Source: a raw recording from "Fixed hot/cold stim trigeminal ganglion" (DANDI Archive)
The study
Larval zebrafish are imaged by two-photon microscopy while flowing water is warmed and cooled in a fixed sequence, to ask how neurons of the trigeminal ganglion (somatosensory neurons of the head) respond to hot and cold. The archive also names the lateral hypothalamus.

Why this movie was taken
It is one of many, with several planes per fish, each with its own run; nobody chose it for what it shows. Fish 42, 5 days old, nac -/-, Elavl3-H2B:GCaMP6s: neuronal nuclei brighten as calcium rises. Single panel, one plane (index 0) aimed at the trigeminal ganglion; neighbouring brain and ganglia may be included, and no structure is labelled. The file name says 'vglut', possibly a second label. Clip 0-1073 s, 198 frames, each averaging 13 raw frames (5.4 s), so brief events are blurred. Pixels 0.434 µm, field about 167 µm. Smoothed, fixed contrast, no motion or bleaching correction; sideways or depth shifts can mimic activity. Water: about 24 °C at the start, 18.8 at 78 s, 25 at 117 s, 29.8 at 163-175 s, 32.8 at 232 s, 30.8 at 324 s, 18-19 at 414-508 s, about 25 at 544-627 s, 32 at 675 s, 31.1 at 748 s, 25.5 at 804 s, 18-18.5 at 921-970 s, 28.8 at 1021 s, 25.3 at 1052 s, 31.6 at the end.

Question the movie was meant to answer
Does nuclear calcium signal in these cells change with water temperature, and if so in which cells and when?

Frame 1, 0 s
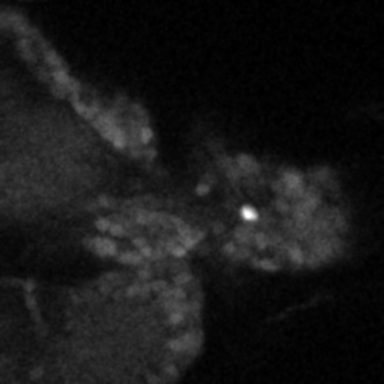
Trigeminal sensory neurons carry touch, chemical and thermal signals from the head's skin into the hindbrain. Their cell bodies sit in a ganglion beside the brain, here most likely the loose cluster of nuclei lateral to the larger tissue masses. Those masses look like brain, with densely packed nuclei bordering dim, even regions that are probably neuropil, where a nuclear indicator gives little signal. In other work on larval zebrafish, heat opens TRP channels such as TRPV1 in some of these neurons, while cold detection is less well understood. Calcium enters as the neurons fire and spreads into the nucleus, where H2B-GCaMP6s reports it over seconds, slower than the spikes themselves. Cooling and warming the water should therefore show which cells prefer cold, heat or change itself.

At about 24 °C, before the first cooling, most nuclei are dim and fairly even, consistent with low resting calcium. One compact nucleus within the presumed ganglion far outshines its neighbours. It may belong to a neuron already active at this temperature, but strong indicator expression, an unhealthy calcium-loaded cell or the possible second label would look the same. Only a change linked to temperature can separate these.

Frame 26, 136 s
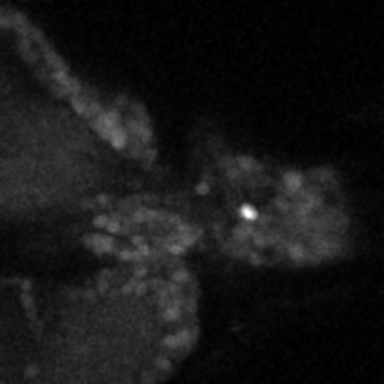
A small set of neurons raises nuclear calcium as the water cools toward its 18.8 °C minimum at 78 s. The first is a nucleus at the ganglion's edge nearest the brain, which fires abruptly at 49 s, near 22 °C, and decays over about 20 s. A second ganglion neuron climbs from about 54 s, stays high through 76 s and is quiet by 87-93 s. Brain nuclei also light up, including one at the lateral tip of the upper cell band and one beside the lower neuropil, both peaking near 76 s, while another in the upper band peaks at 82-93 s as the water begins to rewarm.

Separate nuclei brightening among steady neighbours suggests real firing. The ganglion cells are probably excited by cooling, but one cycle cannot separate cold, falling temperature and spontaneous activity, and the brain cells need not be driven by them.

Rewarming brings a different event. At 104-109 s, near 24-25 °C, a crescent of deep and lateral ganglion nuclei and one nearer the brain appear together, then vanish within a frame. The ganglion's outline bulges outward by nearly 4 µm in the same frames, so a local movement probably lifted deeper nuclei into the plane, although heat-sensitive firing could add to it. The field is quiet by 114-136 s, and the persistently brightest nucleus stays near the display's ceiling.

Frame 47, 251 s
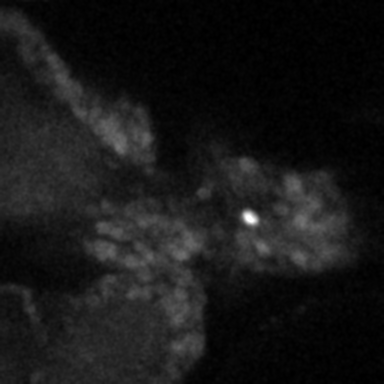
Warming from about 25 °C to 32.8 °C recruits no lasting group of neurons in this plane, but it repeatedly disturbs the ganglion. At 158 s, as the water passes 29 °C, and again at 207 and 218 s, between 30 and 32 °C, the same deep and lateral crescent seen at 104 s appears together with a nucleus nearer the brain, each time mostly gone by the next frame. Weaker versions come at 180-185 and 251 s.

Nuclear calcium elsewhere in this ganglion takes 10-20 s to clear, so losses within 5 s point to movement. The ganglion's outline also bulges outward by up to 4 µm and the texture of its dim nuclei changes the same way each time, while the brain stays nearly still. I would guess that warming makes the larva contract muscles near the ganglion, tilting deeper cells into the plane. Those deeper cells may be heat-excited as well, but this plane cannot show it.

The nucleus that stands out behind the persistently bright one at 251 s belongs to this recurring set, so it is not a late heat response. The cooling-recruited cells and the brain nuclei stay near rest. The persistently bright nucleus shows no clear change, though the display clips its brightest values.

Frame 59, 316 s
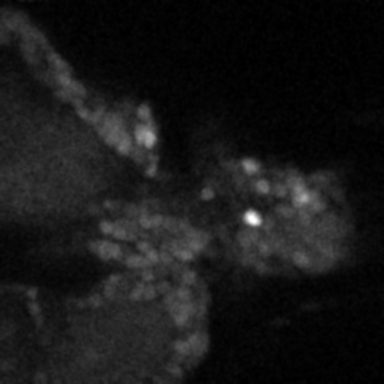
Cooling-sensitive trigeminal neurons begin to climb while the water is still near 31-32 °C. The nucleus at the ganglion's front edge, the edge facing the upper brain band, rises slowly from about 260-270 s, after the water has slipped from 32.8 to 31.6 °C, and reaches about twice its resting signal by 305 s. A cell group farther from the brain follows, then steps up at 316 s together with a cell behind the edge nucleus, as the water starts to fall again. A slow response to that first small drop, then a faster one to renewed cooling, would fit better than heat coding, but a drift of about 1 µm around 255 s may have brought some cells closer to focus.

A nucleus at the brain-facing edge, the one that fired first in the earlier cooling, reappears only at 272-278 s and is gone by 283 s.

Brain nuclei at the lateral tip of the upper band flicker in single frames at 278 and 300 s, when the ganglion also shifts slightly, so movement probably contributes. From 316 s they brighten and stay bright. That lasting rise starts as cooling begins, as it did in the first cycle, although other inputs could drive it.

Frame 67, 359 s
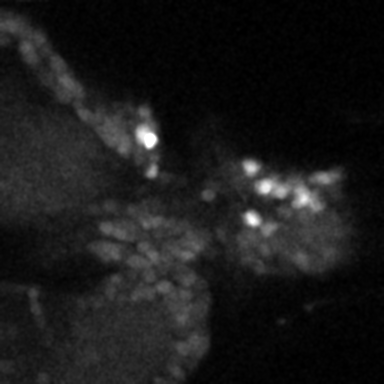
A group of trigeminal neurons now raises nuclear calcium together as the water cools from about 31 °C toward the 18-19 °C reached by 414 s. The front-edge nucleus and the cell group farther from the brain strengthen first. The nucleus behind the edge cell follows by 338-343 s, and nuclei between and lateral to them join by 354 s. Deeper ganglion nuclei stay dim and tissue position barely changes, so firing explains this better than a focus shift. Recruitment before the cold plateau suggests these cells sense falling temperature or have relatively warm cold thresholds; the plateau should help separate these.

The upper band's lateral tip brightens in parallel and is still very bright at 359 s, near the display's ceiling. It may receive cooling-related input or share the drive.

The late warm-period rise now looks more like the start of this response than heat coding. A neuron touching the rear side of the persistently bright one appears weakly at 349 s and again at 359 s. It lies about 8 µm from the nucleus that stood out there at 251 s, so it is a different cell.

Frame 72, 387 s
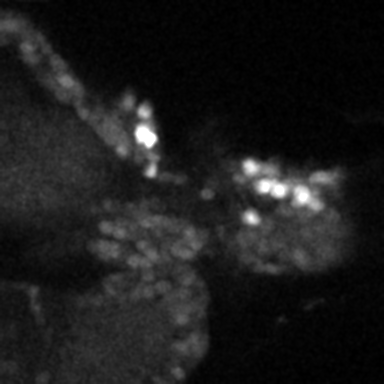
The cooling-recruited trigeminal neurons keep nuclear calcium high as the water falls further, and a few more join. The front-edge cell and the group behind and lateral to it stay bright throughout. A nucleus within that group strengthens by about 370 s and remains strong, and a weaker one beside the edge cell emerges by 381-387 s. Such staggered recruitment could reflect different cold thresholds or slow nuclear calcium build-up. The high signal has outlasted a brief burst, so these cells are probably still firing, but only the plateau can separate cold from falling temperature.

The persistently bright nucleus does the reverse, losing about a quarter of its signal since the mid-330s while its neighbours gain. It may be a neuron active in warm water and quieted by cold, though slow tissue drift could also dim it.

At the brain band's lateral tip, the two brightest nuclei stay high and two adjacent ones brighten. Relay of cold input or a shared response to cooling could explain this.

The neuron just behind the persistently bright one dips at 365 s, fires at 370-376 s and is nearly gone by 387 s. A nucleus at the ganglion's rear margin rises at 365 s, peaks at 371-376 s and fades too. Each decays over 10-20 s, as nuclear calcium should, so brief firing fits better than movement.

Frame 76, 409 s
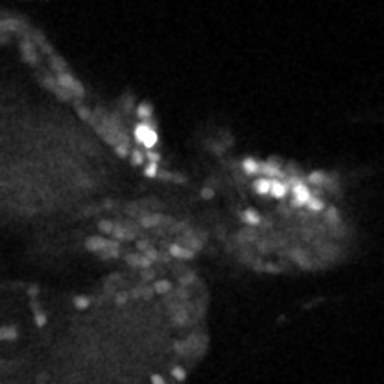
Brain neurons now join the cooling response as the water nears its coldest, while the recruited trigeminal neurons hold their nuclear calcium high with little further recruitment. One nucleus in the cell layer facing the lower neuropil brightens by 398 s. At 403 s several widely separated nuclei around that neuropil light up together, and by 409 s a pair in the middle cell mass and another nucleus at the upper band's lateral tip follow.

Near-simultaneous onset in scattered cells points to a shared drive, probably strong cold input reaching central circuits, or arousal or a movement attempt triggered by cold. A nucleus beside this neuropil also lit up near the first cold minimum, which favours a link to cold. The later onset fits downstream recruitment or a colder threshold, but does not prove a trigeminal source.

The persistently bright nucleus keeps dimming and by 409 s has lost over 40% of its signal since the mid-330s. Neighbouring dim nuclei hold their level, so bleaching is unlikely; cooling may be silencing a neuron that was active in warm water. The ganglion drifts by about 1 µm over this stretch, however, so part of the loss, and the weaker changes elsewhere, remain uncertain.

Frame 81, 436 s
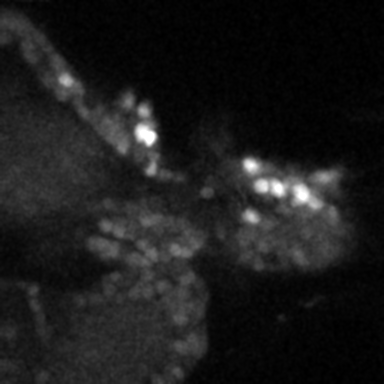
The trigeminal neurons keep firing through the first 20 s of the cold plateau, while the brain response proves transient. The front-edge cell, the pair behind it and the main lateral cell stay bright to 436 s, although some weaker edge nuclei fade. Nuclei scattered around the lower neuropil dim from about 414 s and are near rest by 430-436 s, so this indicator can fall within that time. Persistent ganglion signal therefore favours tonic coding of cold over sensing of cooling alone, though slow adaptation remains possible. The brain cells fit a single burst, from adapting central circuits or a brief arousal or movement event.

The neuron behind the persistently bright one rises again at 414 s, peaks at 419 s and is nearly gone by 436 s. It now fires intermittently during both cooling and cold, which argues against a heat-specific role. The persistently bright nucleus itself stops fading and holds its reduced level once the water temperature settles.

At the upper band, one nucleus along its length and another near its tip strengthen as others fade; slight depth movement may contribute.

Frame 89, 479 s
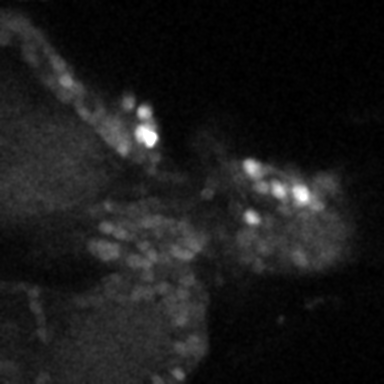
The cold-recruited trigeminal neurons now diverge while the water stays at 18-19 °C. The main lateral cell and the front-edge cell keep nuclear calcium high, more than a minute after the water reached the plateau. Of the pair behind the edge cell, the one nearer the brain fades steadily and is weak by 479 s, its partner dims less, and the dimmer nuclei at the ganglion's lateral corner also decline. The persistently bright nucleus holds the lower level it reached on cooling, so bleaching or a general focus loss is unlikely. My tonic-coding reading therefore fits only some cells; others appear to adapt, through channel desensitisation or reduced excitability, I would guess.

A neuron beside the front-edge cell appears at 452 s, peaks near 458 s and is nearly gone by 474 s, suggesting a late burst without a new temperature step.

In the brain, the upper band's two brightest tip nuclei stay high while a nucleus below them fades. Around the lower neuropil, part of the earlier burst returns: at 441 s one cell facing it and two at its outer margin fire again together and fade over the next 20 s or so, while the others stay quiet. Recurrence at constant temperature fits bouts of arousal or movement better than a response to cooling.

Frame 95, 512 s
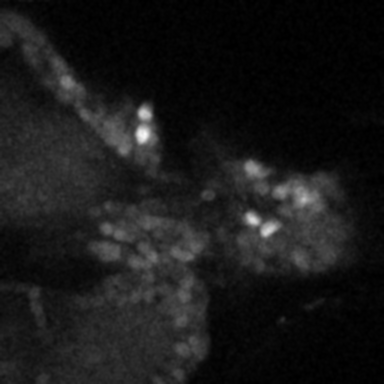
The cold-recruited trigeminal neurons lose nuclear calcium as the plateau ends. The main lateral cell is still strong at 490 s, dims from 496 s and falls sharply by 507-512 s, while the front-edge cell and those behind it fade only modestly. Because the decline starts while the water is still reported at 18-19 °C, I would guess slow adaptation first, with any early warming adding to it. My tonic-coding reading of the main lateral cell was therefore too strong. Fainter nuclei emerging around it suggest depth movement also contributes.

The neuron just behind the persistently bright cell fires abruptly at 512 s, going from near background to among the brightest within one frame. Onset near the start of warming hints at a response to rising temperature, but the same cell fired during cooling and on the cold plateau, which makes intermittent firing equally plausible.

At the upper band's tip, the brightest nucleus fades from 496 s while its two neighbours persist, so these brain cells do not share one time course.

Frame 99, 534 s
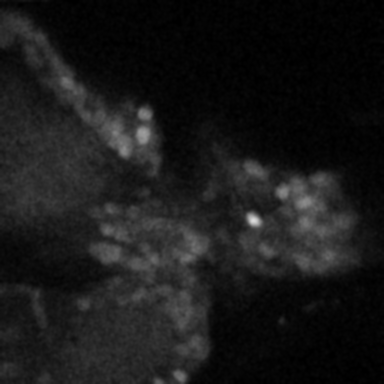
Rewarming from the 18-19 °C plateau toward 25 °C coincides with loss of the cold-related activity. The front-edge trigeminal neuron, still strong at 512 s, dims steadily to a faint nucleus by 534 s, as expected if less cold drive reaches it and nuclear calcium clears over seconds. The upper band's two tip nuclei decline alongside it through 528 s, which supports a shared cold-related drive. At 534 s they partly return while the deep crescent of ganglion nuclei reappears, as it did during the earlier warming ramps. The ganglion's texture changes in the same way as before, so a movement linked to warming is more likely than renewed firing. Cells behind the edge cell keep some signal, so shutdown is uneven.

The persistently bright nucleus, dim throughout the cold, brightens by about a third between 512 and 529 s and falls back by 534-540 s. This could be a brief response to rising temperature.

The neuron behind it halves by 517 s and is nearly gone by 523 s, just as a neuron at the ganglion's rear margin flashes, then fades by 534 s. Both also fired during cooling, so intermittent firing or another stimulus, such as touch or flow, remains plausible.

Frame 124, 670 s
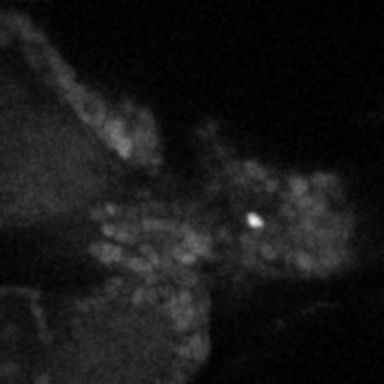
The cold-driven activity shuts off once the water settles near 25 °C. By 556 s the trigeminal neurons behind the front edge and the upper band's tip nuclei have fallen close to their neighbours, and no group re-ignites through 626 s. The ganglion and brain outlines persist, so a whole-field focus loss cannot explain this; removal of cold drive plus slow nuclear calcium clearance can. Single cells still fire at stable temperature: the rear-margin neuron at 594 s and one nucleus along the upper band at 599 s, probably spontaneously.

Warming toward 32 °C again recruits no lasting group, but it stirs scattered activity. A neuron behind the front edge flashes at 632-638 s, the upper band's tip nuclei brighten at about 638-654 s, and at 665 s the deep ganglion crescent reappears for one frame, with the outward bulge that suggests movement.

The persistently bright ganglion nucleus, dim since the cooling, doubles between 643 and 654 s, then fades gradually through 670 s. Having faded on cooling and flared in both rewarmings, it may be a neuron excited by warmth. The first cooling did not dim it and display clipping hides its earlier range, so spontaneous firing or drift remains possible.

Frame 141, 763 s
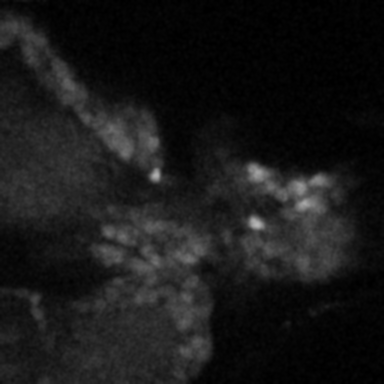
Renewed cooling re-excites the front and lateral group of trigeminal neurons. The front-edge cell creeps up from about 690 s as the water slips from 32 toward 31 °C, and the group is only slightly clearer at 746 s, then bright together by 763 s, as the water heads for 25.5 °C at 804 s. Deeper ganglion nuclei barely change, so firing explains this better than a focus shift. By interpolation the water is still near 29-30 °C, warmer than the steady 25 °C at which these cells were quiet. A fixed cold threshold therefore fits poorly. They probably sense cooling relative to a recently adapted temperature, with prolonged firing in some cells on the cold plateau. Mammalian cold-sensitive nerve endings behave alike, firing transiently on cooling and steadily in the cold [PMC4591370].

In the warm phase, the rear-margin neuron fires from 675 to 692 s, and a nucleus behind the front edge glows at 719-741 s. At 687 s, and more weakly at 714 s, the deep crescent reappears for a frame, again as in earlier warm periods. The persistently bright nucleus dims by 686 s while the water stays warm, then flares at 752-757 s as cooling starts, which weakens any simple warmth coding.

A nucleus at the upper band's extreme tip brightens by 746 s, before the strong ganglion rise, so that rise is unlikely to have triggered it.

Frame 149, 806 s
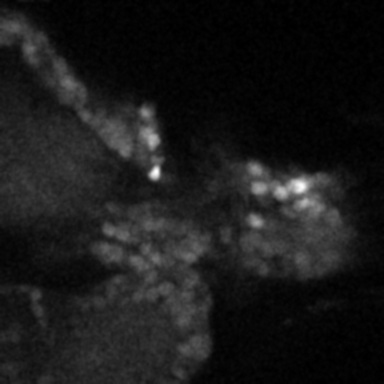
A second set of trigeminal neurons joins the cooling response as the water approaches 25.5 °C, while the first begins to diverge. Two nuclei between the front-edge cell and the lateral group are weak at 790 s but bright by 801-806 s, and an adjacent lateral-group neuron strengthens from about 768 s to become the ganglion's brightest. Meanwhile the front-edge cell fades gradually from 779 s and the most lateral edge nucleus dims. Staggered recruitment probably reflects different sensitivities to the size of the temperature drop, and fading during continued cooling suggests adaptation. The nucleus nearer the lateral group builds over about 25 s while deeper nuclei hold still, so firing explains it better than movement; its fainter partner is less certain.

Strong activity near 25.5 °C on the way down, against quiet at a steady 25 °C after rewarming, further supports sensing relative to recent temperature over a fixed cold threshold.

The upper band's extreme tip neuron grows brighter, a neighbour flares around 784 s, and a short row beside it is bright by 806 s. This brain region again tracks cooling, though its early start still argues against a simple relay from these ganglion cells.

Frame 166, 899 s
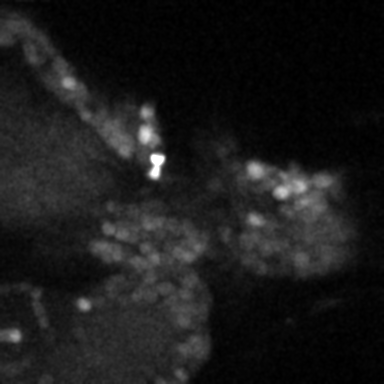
Further cooling re-excites the front-edge trigeminal neuron and recruits brain neurons again. The front-edge cell sinks to a weak signal by 850 s, while the water drifts only from 25.5 to about 24 °C, recovers by 872 s as faster cooling begins, and stays strong toward 18 °C. Its earlier fading therefore looks like reversible adaptation, probably overcome by renewed or stronger cold drive. Of the two late-recruited cells, one fades steadily and is near rest by 839 s, while the other dips at 834-839 s and recovers. The brightest lateral cell falls from its peak and recovers only partly.

The persistently bright nucleus flares at 850 s and decays over the next 20 s, so it is probably a live neuron that fires intermittently.

Two brain sites near the lower neuropil light up by 882 s and strengthen through 899 s, as does one upper-band nucleus. One of these sites has now been recruited in all three deep coolings, each time once the water falls to about 20-22 °C, which strengthens its link to cold, though arousal or movement could still mediate it. At the band's extreme tip, two adjacent neurons flare at 894-899 s, far more than other cells.

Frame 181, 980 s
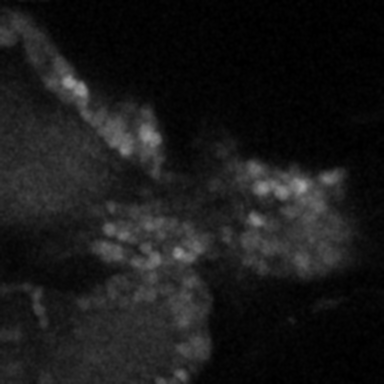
The trigeminal neurons keep firing through most of the second cold plateau, then lose nuclear calcium as it ends. The front-edge cell and the lateral cells behind it stay bright at 18-18.5 °C until about 953 s. The front-edge cell dims by 970 s and the others by 980 s, as warming begins. This repeats the first plateau and suggests prolonged cold coding with some adaptation, then withdrawal of cold drive. A nucleus between them instead strengthens from about 954 s, while the water is still cold, and another at the lateral corner brightens by 970-975 s, probably through late firing, with slight depth movement possible.

Brain cells follow different time courses. The two sites near the lower neuropil hold until 926 s and fade by 953 s while the water is still cold, so this response is transient but longer than the earlier burst. Cells at that neuropil's outer margin fire at about 916-937 s and again at 970 s, more like repeated bouts. The extreme-tip pair collapses by 915 s; one cell fires again around 921-932 s. Two larger neighbours persist, then drop sharply between 970 and 980 s, consistent with sustained cold-related input ending, while a third fades from about 959 s.

A middle-mass nucleus brightens at 980 s, possibly with warming, though one onset cannot show this.

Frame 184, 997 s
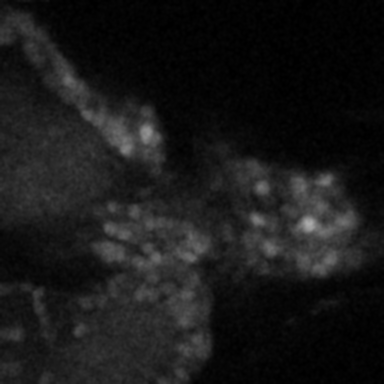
Rapid rewarming, probably into the low-to-mid 20s °C by interpolation, shuts down the cold-recruited trigeminal neurons. The row behind the front edge dims through 986 s. By 991 s only its cell nearest the brain remains distinct, consistent with cold drive ending while nuclear calcium clears.

As they fade, the deep ganglion crescent that appeared during every earlier warming returns. One of its neurons is weak at 991 s and the brightest ganglion nucleus by 997 s, while the dim nuclei around it sharpen in the same pattern as before. A movement evoked by warming therefore probably brings these cells into the plane. This neuron is much brighter relative to its crescent neighbours than it was at 158 s, however, so it may also be firing more.

In the brain, the bright pair along the upper band fades while an adjacent pair nearer the tip brightens at 986-991 s and is gone by 997 s. That loss within one frame is faster than nuclear calcium clears elsewhere, so movement cut the signal short even if the rise was a burst. The middle-mass nucleus I linked to warming at 980 s is already dim at 986 s, so it shows no sustained warm response.

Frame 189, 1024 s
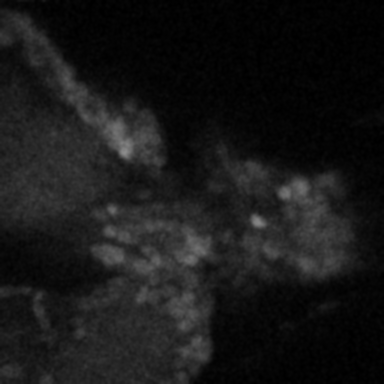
The cold-recruited trigeminal neurons stay mostly quiet as the water rewarms to 28.8 °C at 1021 s, as expected once cold drive ends. The deep ganglion neuron I noted at 997 s vanishes by 1002 s, together with the crisp nuclei around it. Such a synchronous loss within one frame is faster than nuclear calcium should clear, so its appearance was mainly a brief depth shift, perhaps a twitch evoked by warming, rather than a sustained response to heat.

With the ganglion then steady, the persistently bright nucleus strengthens modestly from 1013 s, though it remains far dimmer than at the start. A neuron beside the lateral group, one of those recruited late in the last cooling, emerges by 1019 s and is clear by 1024 s, while the adjacent lateral cell that was then the brightest strengthens slightly. The original front-edge cell stays at rest. Warmth could excite the pair, but the water turns toward 25.3 °C at about this time, so early cooling or spontaneous firing remains possible.

At the upper band's tip, one nucleus flashes at 1019 s and is gone by 1024 s; its loss is too fast for calcium clearance alone, so movement may contribute.

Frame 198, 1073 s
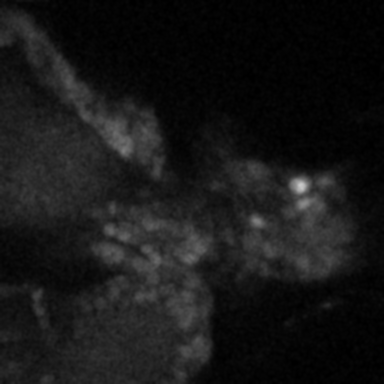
Modest cooling is enough to re-excite part of the lateral trigeminal group: the lateral neuron that was brightest in the previous cooling climbs from about 1024 s and peaks near 1040 s as the water falls from 28.8 toward 25.3 °C. The neuron beside it stays bright through 1057 s. The original front-edge cell and most of the rest of the group stay near rest, so these two are probably the most sensitive to a small drop. With water still well above the cold plateaus, this again favours sensing of a drop from recent temperature over a fixed cold threshold, and makes early cooling likelier than warmth for the brightening at 1024 s.

The end fits less neatly. The lateral neuron weakens by 1063 s, yet is strong again at 1068-1073 s as the water warms to 31.6 °C. A cell behind it appears at 1057 s and persists, while its neighbour is lost by 1068 s. Slow calcium clearance does not explain a rebound, so warming or change itself may excite this cell. The deep crescent reappears faintly at 1068 s, however, so the ganglion is shifting again and movement is equally plausible.

One nucleus at the upper band's extreme tip flashes at 1068 s and fades by 1073 s. No lasting heat-responsive group appears; cooling remains the best-supported drive.

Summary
Trigeminal neurons carry temperature signals from the head's skin into the brain. Here a minority of presumed trigeminal neurons, mostly along the ganglion's front and lateral edge, raised nuclear calcium during cooling. A few cells lit up in the first cooling (49-76 s). A larger group rose together from 316-359 s, held through much of the 18-19 °C plateau with uneven adaptation, and faded around its end and during rewarming (496-556 s). The third cooling re-excited this region from 763 s, before the water was cold, and activity fell as warming returned (970-991 s). A last small drop re-excited two lateral cells (1024-1057 s) but not the front-edge cell. Nuclei at the upper brain band's tip often followed the same cycle, while scattered brain cells fired more briefly near the coldest water (403-409 and 882-926 s). Warming did something different: in single frames, and almost only then or in warm water, the ganglion bulged and the same deep nuclei appeared (104-109, 158, 207, 218, 534, 665, 687, 997 s). Their one-frame loss points to movement.

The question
Partly. Nuclear calcium rises with cooling in a subset of ganglion neurons and in some brain nuclei. The 387 and 899 s frames show this best against 0 s, and the losses by 556 and 991 s support it. Several cells stay bright on the cold plateau, so the response combines cooling and cold, with adaptation. A second recorded plane of this fish shows the same front and lateral cooling response. No lasting heat-responsive group appeared. The deep nuclei seen during warming repeat reliably, but with a ganglion shift that could reveal already bright cells; they may be heat-excited and this plane cannot tell. The persistently bright neuron dimmed by over 40% from 327 to 409 s as the water cooled and flared in two rewarmings (518-529 and 643-670 s). It also flared on cooling (752, 850 s), so its tuning is unclear. Depth shifts, unconfirmed anatomy and few cycles prevent firm counts or thresholds for single cells.

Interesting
1. Neurons were active at an interpolated 29-30 °C during cooling (763 s) but mostly quiet at steady 25 °C (626 s). They may sense temperature relative to recent exposure, through channel or membrane adaptation, much as mammalian cold-sensitive nerve endings combine a transient response to cooling with steady firing [PMC4591370]. Confidence is moderate, because temperature at the skin and slow nuclear calcium complicate timing. Equal cooling steps from different holding temperatures, at several rates, would test it.

2. Every rapid warming ramp brought the deep crescent into view. A deeper or shifted plane of the same fish shows it for several frames in a row, again with an outline shift. Warming may trigger a local muscle contraction, heat-sensitive neurons may sit there, or both. I am confident of the movement and unsure of the firing. Volumetric imaging in paralysed larvae would separate them.

3. The upper band's tip tracked cooling, yet part of it brightened by 746 s, before the strong ganglion rise, and an adjacent pair flared alone at 894-899 s. Another sensory route, local thermosensitivity or arousal could explain this. Confidence is low to moderate. Atlas registration, tail tracking, and ablation or silencing of the ganglion on both sides would separate these.

